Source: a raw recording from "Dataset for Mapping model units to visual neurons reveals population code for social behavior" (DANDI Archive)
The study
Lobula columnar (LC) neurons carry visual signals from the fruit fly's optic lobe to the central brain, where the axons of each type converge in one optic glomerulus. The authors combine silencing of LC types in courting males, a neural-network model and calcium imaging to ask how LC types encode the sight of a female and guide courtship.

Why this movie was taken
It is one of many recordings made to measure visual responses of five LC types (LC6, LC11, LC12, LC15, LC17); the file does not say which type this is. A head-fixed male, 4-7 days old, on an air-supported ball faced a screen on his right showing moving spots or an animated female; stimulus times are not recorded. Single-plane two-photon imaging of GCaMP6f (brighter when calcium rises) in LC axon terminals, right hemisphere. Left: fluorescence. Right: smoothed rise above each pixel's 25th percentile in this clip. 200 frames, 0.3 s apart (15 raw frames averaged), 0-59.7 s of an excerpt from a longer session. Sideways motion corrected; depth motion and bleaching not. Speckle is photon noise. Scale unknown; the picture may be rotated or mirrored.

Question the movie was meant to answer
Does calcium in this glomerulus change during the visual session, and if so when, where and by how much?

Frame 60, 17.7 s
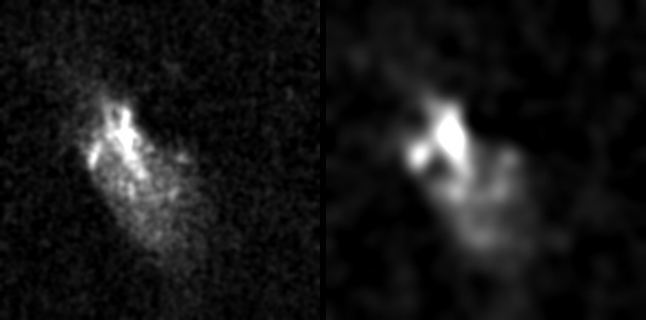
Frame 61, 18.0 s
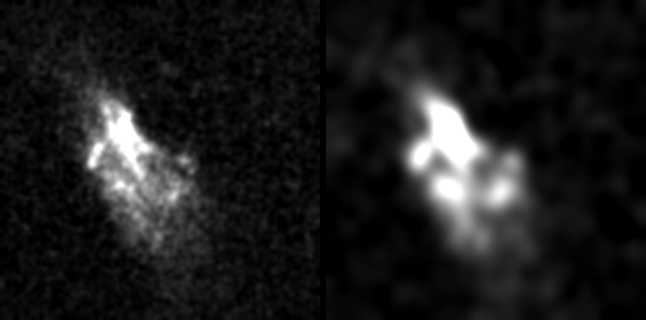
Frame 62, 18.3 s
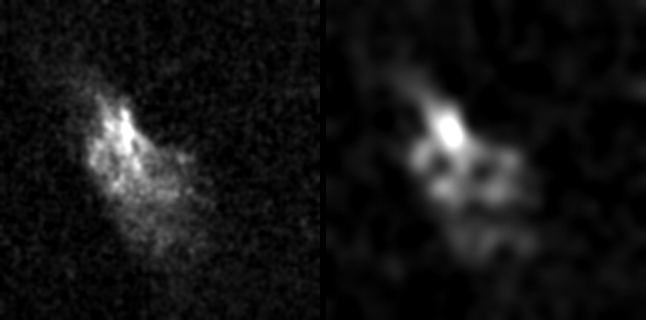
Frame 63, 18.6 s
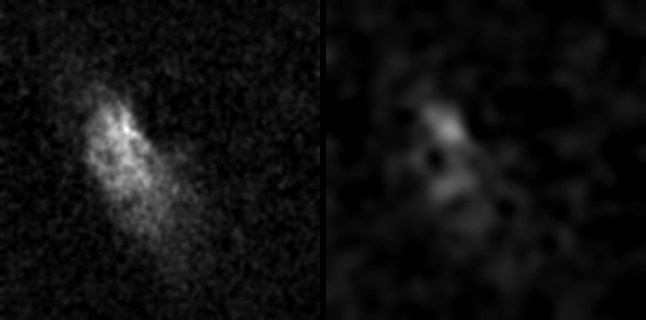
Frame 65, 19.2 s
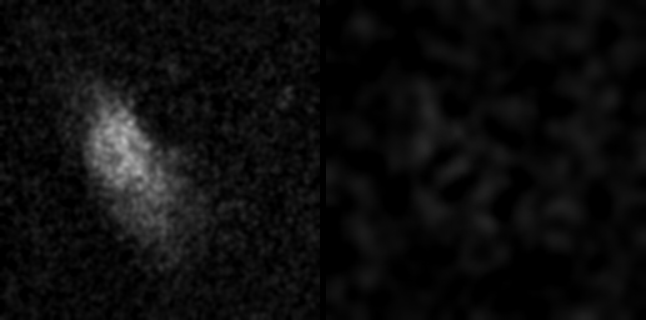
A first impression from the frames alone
The same strand-plus-marginal-spot layout lights up in two episodes 18 s apart, while the episodes at 12 and 32-33 s use other sites. Seen: at 17.7-18.0 s and again at 36.0 s the LC terminals brighten along a thin strand through the denser lobe, in a separate spot on its margin and in a focus on the opposite flank. According to the notes, the strand returns weakly at 48.6 s. The 12.0 s signal is blob-like and the 32.4 s signal is diffuse, with other foci. Established: in most LC types the glomerulus largely loses its retinal map, but individual axons keep fixed arbors. Inference: one subset of axons may be recruited repeatedly by the same stimulus position or feature, so the identity of the active axons could be readable even in a non-retinotopic glomerulus. Alternatively, the same small brain displacement may recur and expose the same bright processes.

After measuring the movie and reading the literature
Same nerve-ending pattern lights up in two flashes
In one minute of one fly's recording, two of four flashes of activity in a cluster of visual nerve endings showed nearly the same fine pattern while the other two did not; the likeliest reason is that the same cells were active twice, but the cause could not be tested and similar single-branch signals are already known.

What could not be tested comes first. Without stimulus times, ball tracking, a red marker or sparse labelling, the cause of this recurrence, and whether single axons are involved, stay open.

Lobula columnar (LC) cells of one type bundle their endings into one glomerulus. The first reader saw a strand, a marginal spot and an opposite focus light up near 18 s and 36 s, and other sites at 12 s and 32 s.

The observation holds for this clip. There are four main episodes and one of their six pairs matches: the two strand episodes, r = 0.80 (bootstrap 0.70-0.87), after removing whatever looks like the resting image, its shift or blur. The other pairs lie between -0.36 and 0.12, although the weaker maps are reliable enough to show a match. The best fit is at zero shift. Without saturated pixels the match is 0.73, and re-registering frames changes nothing.

Some details are weaker than written. Frames 109 and 121 overlap modestly; nearly all tissue brightens at 18 s; strand and opposite focus rise somewhat at 12 s. The strand at 48.6 s is one frame and loses its match without the saturated pixels.

Averaging or rigid shifting cannot copy a pattern across 18 s, and simulated shifts of the resting image do not make it. Depth motion is harder to exclude. Specks outside the glomerulus do not clearly change in the first strand episode, but one is slightly low in the second (z -1.9). Against motion, tissue brightens without dimming, no graded form appears at rest, and removing quiet-time variation leaves r = 0.78. The best explanation is that the same subset of axons was strongly active twice, about 80% likely. A single population recruited non-linearly remains possible.

That the same stimulus position was responsible is untested. Female sequences repeat every 10 s and no such recurrence is seen.

Of five other movies three are testable: one shows a shared pattern in three of six episodes, one does not, one is mixed and motion-contaminated. Recurrence is not general in this sample.

The source paper sums each glomerulus. The nearest known result is that putative LC6 boutons have focal receptive fields (PMC7744102); several axons spanning a glomerulus respond to looming (PMC5293491), and location is theoretically carried by which cells are excited (PMC9849133). What is left as new is small: a whole pattern recurring in two of four responses of an unnamed type. It is a real, expected case of a known kind.

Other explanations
(1) Recurring depth displacement exposing the same processes, about 10%. For: apparent 2-2.6 px shift at frames 60, 61, 122, which uneven brightening alone could cause; one of two outside specks is lower in episode 4 (contrast 11.1 vs quiet 15.0, z -1.9; the other z -0.9), and both tend low in episode 3 (z -1.1), so some displacement is possible. Against: specks in episode 2 z 0.0 and -1.3 (none clearly changes); in-plane shifts of the resting image by up to 10 px in each direction reproduce the map at r at most 0.36 and lower mean brightness, whereas +46 display units is seen; no graded form in quiet frames (max r 0.29). A z-stack or red marker would decide; neither exists here.
(2) Uniform gain on the resting picture, about 2%. Against: resting image and its derivatives explain at most 33% of map variance.
(3) One population at different strengths, with recruitment or threshold making weak maps look different, about 8%. For: episodes 1 and 3 are the weaker ones; strand and opposite focus also rise somewhat in episode 1. Against: weak maps are reliable yet uncorrelated or negatively correlated with the others. Non-linear recruitment is not excluded.
(4) Self-generated rather than stimulus-driven activity: untestable here; concerns cause, not the repeated pattern.

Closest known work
Nearest: PMC7744102 (opened), LC6: Figure 3-figure supplement 3 caption reports putative bouton ROIs inside the glomerulus, about 30% with focal receptive-field maps from 3 trials of flashing squares. Same: separate active sites in a glomerulus without obvious map carry position-specific signals. Differs: known stimulus and cell type, ROIs one at a time. Left as new: only that a whole spatial pattern recurs in two of four responses of an unidentified type, with cause unknown.
PMC5293491 (opened): looming evokes responses in several axons spanning LC6/LC16 glomeruli, then integrated; no recurrence test in passages read.
PMC9849133 (opened): location is theoretically encoded by which cells of a type are excited, mostly without axon topography; anatomy supplies the mechanism, not the activity map.
PMC9651947 (opened): trial-to-trial gain of whole glomeruli, not sub-patterns.
PMC8270923 (opened): axon subgroups within Xenopus olfactory glomeruli separated by activity correlation; other system.

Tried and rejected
Gain, in-plane shift and focus regressors, saturation, displaced-map null, quiet-frame components, re-registration of event frames and simulated shifts of the resting image: none removes the match. Projection or averaging: there is no projection (single plane). Averaging 15 raw frames only blurs time within 0.3 s and can merge axons active one after another within a frame, but cannot copy a pattern between frames 60 frames apart. The 6 px smoothing and baseline subtraction concern the right panel, not used for the map correlations. Rigid shifting could leave residual shifts, tested in a check. Excerpting matters: a 60 s clip gives only 4 episodes, chosen because they were visible. Single-plane imaging leaves depth motion open. Search for 10 s repeats: none seen. Uncorrected repeats in other5/other6 partly reflect common quiet variation (quiet |r| 95th percentile 0.58, 0.69), so corrected values are used. Literature searches: checks.

